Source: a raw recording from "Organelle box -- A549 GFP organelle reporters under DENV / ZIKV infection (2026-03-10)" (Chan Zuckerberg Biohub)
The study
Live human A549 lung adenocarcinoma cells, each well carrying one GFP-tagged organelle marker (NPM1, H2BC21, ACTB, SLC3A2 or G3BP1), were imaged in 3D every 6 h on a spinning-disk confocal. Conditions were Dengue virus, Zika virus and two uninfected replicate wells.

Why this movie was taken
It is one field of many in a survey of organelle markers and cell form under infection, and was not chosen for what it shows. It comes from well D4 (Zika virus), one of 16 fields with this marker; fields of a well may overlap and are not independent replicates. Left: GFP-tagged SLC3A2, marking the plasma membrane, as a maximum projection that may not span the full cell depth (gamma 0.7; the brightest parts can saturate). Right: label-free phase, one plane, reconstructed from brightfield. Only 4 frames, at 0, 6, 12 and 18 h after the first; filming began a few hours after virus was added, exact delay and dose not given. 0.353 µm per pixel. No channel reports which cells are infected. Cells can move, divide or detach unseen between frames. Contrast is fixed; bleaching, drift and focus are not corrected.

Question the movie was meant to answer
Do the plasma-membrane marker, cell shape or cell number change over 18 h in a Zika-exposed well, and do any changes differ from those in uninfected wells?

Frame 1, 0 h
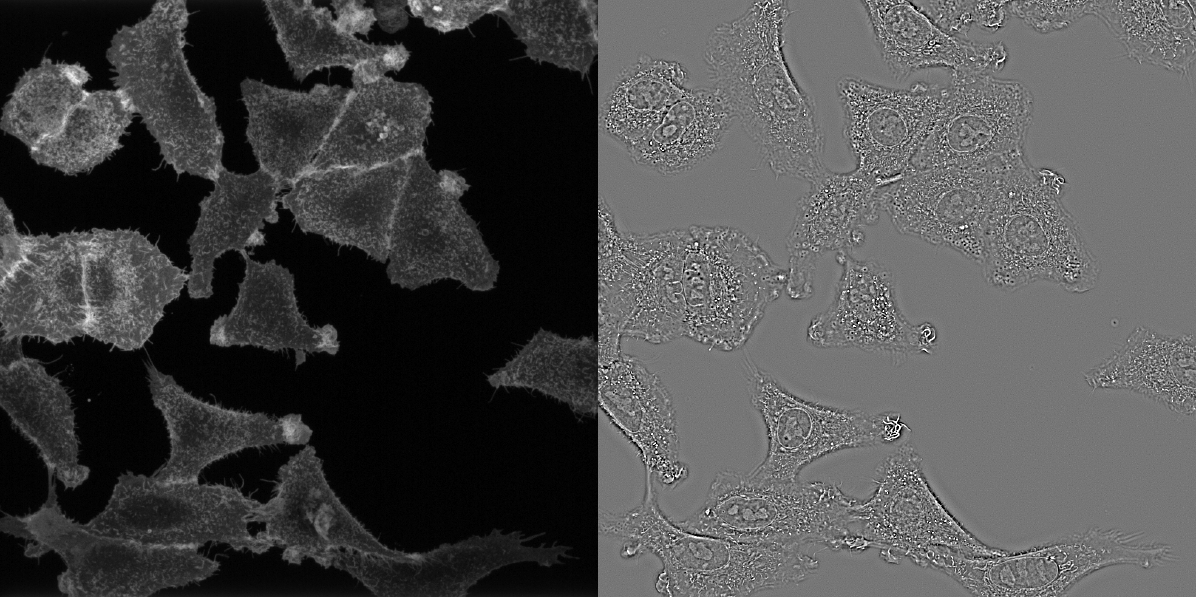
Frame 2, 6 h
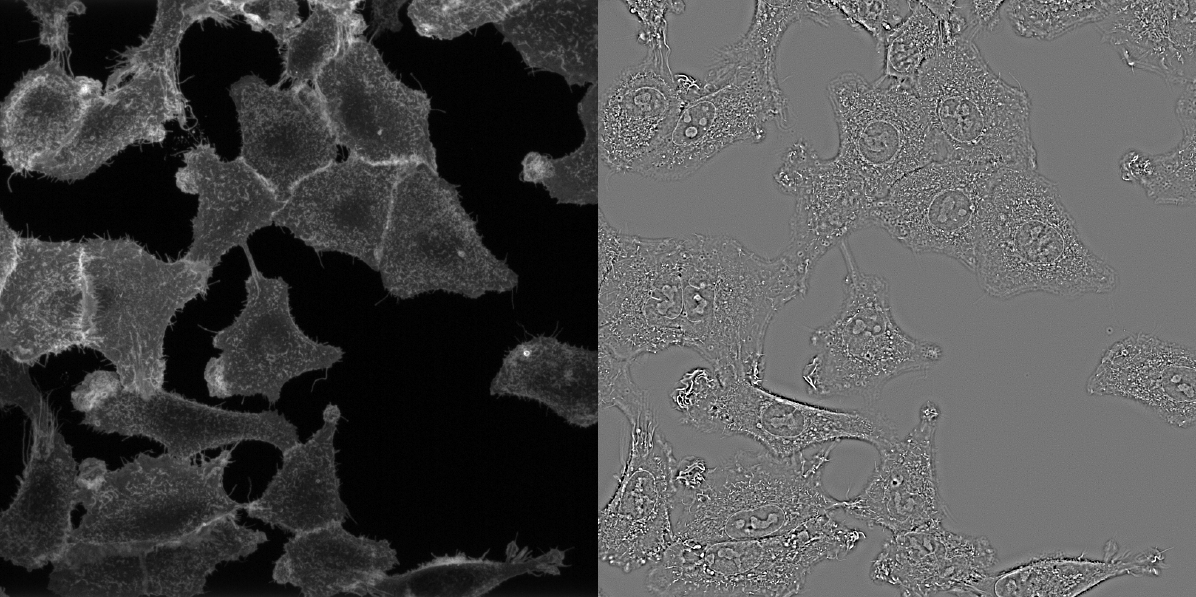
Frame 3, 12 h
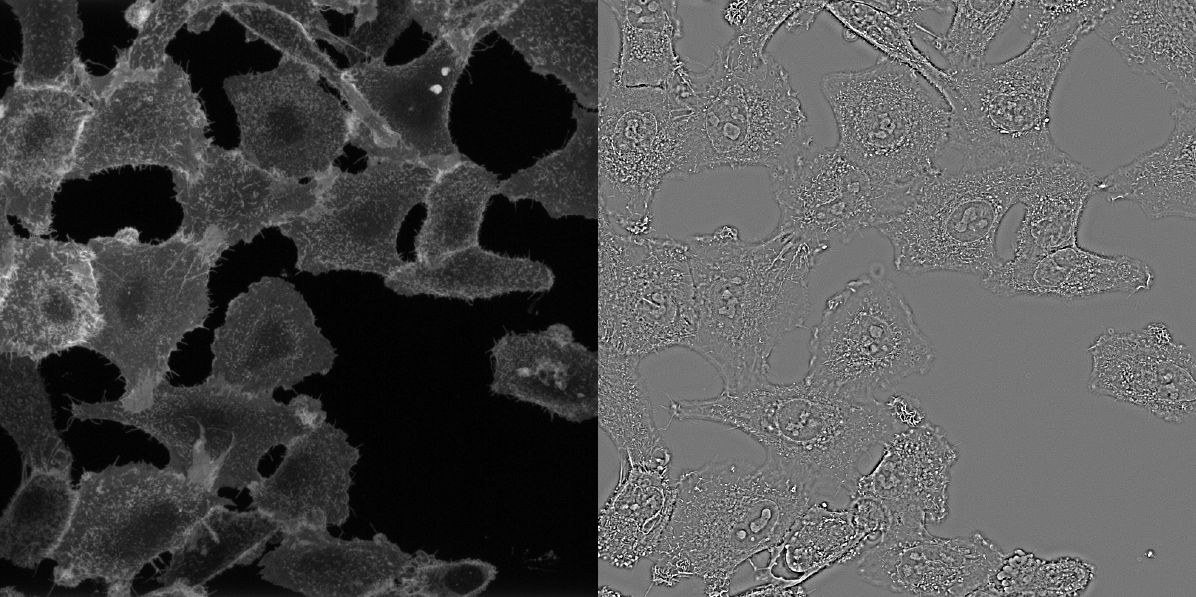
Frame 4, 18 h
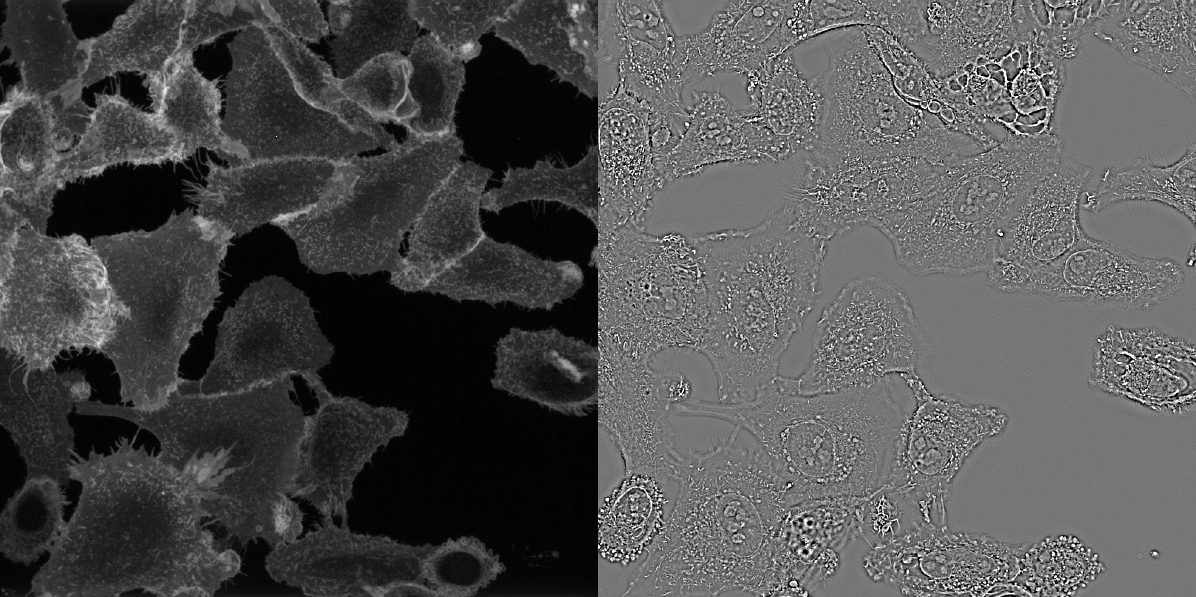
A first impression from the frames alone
Honeycomb of clear, walled compartments around nuclei, with most walls lacking SLC3A2. Seen: by 18 h phase shows large clear compartments with sharp walls around two compact cells, where a spread cell lay at 12 h. SLC3A2 marks the seam between the cells but not most walls. Known: Zika can cause ER-derived vacuoles in other infected cells, and plasma-membrane blebs would be expected to carry a plasma-membrane glycoprotein. Inference: internal vacuoles, fluid pockets under or between the cells, or injury all fit better than simple surface blebs. Walls outside the projected depth could look unlabelled. The notes found this pattern in three Zika fields and in none of three uninfected fields, but the Zika fields share one well and may overlap.

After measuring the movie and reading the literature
Zika-exposed lung cells fill with clear compartments
Late in filming, some cells in 2 of 3 Zika fields and the 1 Dengue field held large clear compartments not seen in 2 uninfected fields, which fits the internal vacuoles already known from Zika, though whether their walls carry the cell-surface marker differed between sites.

What cannot be tested comes first: no channel shows infection, ER or fluid uptake, there is one well per virus, fields may overlap, and I was not blind. One test came out against part of the claim: SLC3A2 is not absent from compartment walls everywhere.

By 18 h, two compact cells in this Zika-exposed field are surrounded by clear, sharply walled compartments where a single spread cell with ordinary granular cytoplasm was seen at 12 h. Whether that cell divided or was joined by a neighbour cannot be told at 6 h spacing. The peak density of phase walls goes 43, 33, 66, 195 px, and the last peak is at the reported place.

On this honeycomb the walls carry no extra SLC3A2 (60.3 against 61.1 beside them), and overlap with GFP ridges matches shifted walls, while true seams stand out (124 against 63). A Dengue-exposed cell shows the same, with overlap below shifted walls. That argues against blebs and against pockets lined by plasma membrane in those two places. But in ZIKV_4 the walls at the top coincide with SLC3A2 ridges more than chance (0.22 against 0.10), so compartments there may be clefts between cells, or the box may include cell borders. The projection limits every such test: phase is one plane, GFP a maximum over a range that may miss depth, so a wall can look unlabelled or labelled by overlap. The projection cannot have made the phase honeycomb itself.

Clear compartments were seen at 18 h in 2 of 3 Zika fields and 1 of 1 Dengue field, one Zika field being ambiguous, and in 0 of 2 uninfected fields. Tiles of the strongest walls in every uninfected frame show rounded cells, blebs, ruffles and granules, not honeycombs. The index alone does not prove this, since such structures also raise it.

The best explanation is virus-associated vacuolation from an internal membrane, ER favoured. Zika is reported to produce ER-derived vacuoles and paraptosis-like death; the original report was closed to me. A549 cells round from about 24 h after Zika infection. Macropinosome vacuoles are a main rival (abstract).

The first reader's observation is right for this field. Its interpretation is partly supported: internal vacuoles fit best here, and fluid pockets remain open for ZIKV_4. The effect is not special to Zika. This is a new case of a known kind. Deciding tests: an ER-lumen marker and fluid-phase dye with viral antigen staining, in full-depth stacks, scored blind across several wells.

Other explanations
1. Fluid pockets under or between cells: seems weak for the main field and DENV_10, where walls carry no SLC3A2 excess, but live for ZIKV_4, where the large lobed compartments lie between closely packed nuclei and their walls coincide with SLC3A2 ridges above chance. About 15% overall; higher for ZIKV_4.
2. Macropinosome or endosome vacuoles (methuosis-like; A549 carries mutant KRAS and vacuolates with Jaspine B, abstract of PMC9267113): large phase-lucent vacuoles fit, and walls could keep or lose SLC3A2. About 15%.
3. Unspecific dying, phototoxicity or a well effect: 2 uninfected fields filmed alike show none, but there is one well per virus. About 10%.
4. Plasma-membrane blebs: at the main and DENV_10 sites walls are at or below chance for SLC3A2 and lie within the cell outline. About 4%. True blebs look different: bead-like rims, seen in uninfected and exposed wells alike.
5. Focus, reconstruction ringing or splicing: local change, aligned panels, same form in other movies. Below 2%.

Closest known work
Nearest that I opened: PMC6971992 (passages read), a review: time-lapse and electron microscopy showed ER-derived vacuoles and paraptosis-like death in Zika-infected cells, vacuoles blocked by a PI3K/Akt inhibitor. Same: large vacuoles under Zika. Differs: no plasma-membrane marker and no A549 or Dengue comparison in the passages read.
Its primary source, Monel et al. 2017, EMBO J (PMC5470047): tried, not in the open collection; known only through papers that cite it (HeLa, fibroblasts, astrocytes).
PMC7508361 (passages read): Zika-infected myoblasts, paraptosis-like vacuolation by electron microscopy at 48 h.
PMC7697661 (passages read): small autophagic vacuoles in Zika-infected neural progenitors; cites Monel for ER origin.
PMC9555206 (passages read): vacuoles in Zika-infected neural progenitors, more at 72 h; heparin affects them.
PMC9431523 (passages read): A549 impedance falls and cells round from about 24 h after Zika infection; no vacuoles in passages returned.
PMC8121593 (abstract only): Dengue exposure vacuolates monocytic phagocytes. PMC9640912 (abstract only): live ER reporter in Dengue infection.
Left as new: only the side-by-side sighting in Zika- and Dengue-exposed live A549 and the site-dependent SLC3A2 result.

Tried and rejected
Measurements against my reading. (a) SLC3A2 on walls, five further boxes besides the main one: ZIKV_4 top above chance at all three thresholds (0.36, 0.25, 0.22 against 0.25, 0.15, 0.10; mean grey 60.5 against 55.4); ZIKV_4 bottom brighter than shifted walls (102.7 against 85.8) with overlap near the 95th percentile; ZIKV_4 right (50 px) not decidable; DENV_10 lower left at chance; DENV_10 honeycomb below chance. Boxes in ZIKV_4 may include true cell borders. The ZIKV_4 bottom box was not inspected as a vacuole site, so I leave it out of the five sites counted. (b) The wall index is not a vacuole detector: at threshold 25 it does not separate conditions well (477 px in ZIKV_4 at 0 h); at 35, uninfected peaks reach 98 px and exposed early frames 100 px. I then looked at the top tiles: uninfected ones (12 per field over all frames) are rounded cells, blebbed cells, ruffles, granules, nuclear borders and one small dark-centred ring, with no honeycomb; exposed tiles at 0 and 6 h are ruffles, blebs, rounded cells and edges. (c) Closed-region detectors missed the visible honeycomb; discarded. (d) Connected-ridge count flagged the main 18 h frame (7 hits, 379 px; controls at most 186) at one threshold only; its contact sheets were blank.

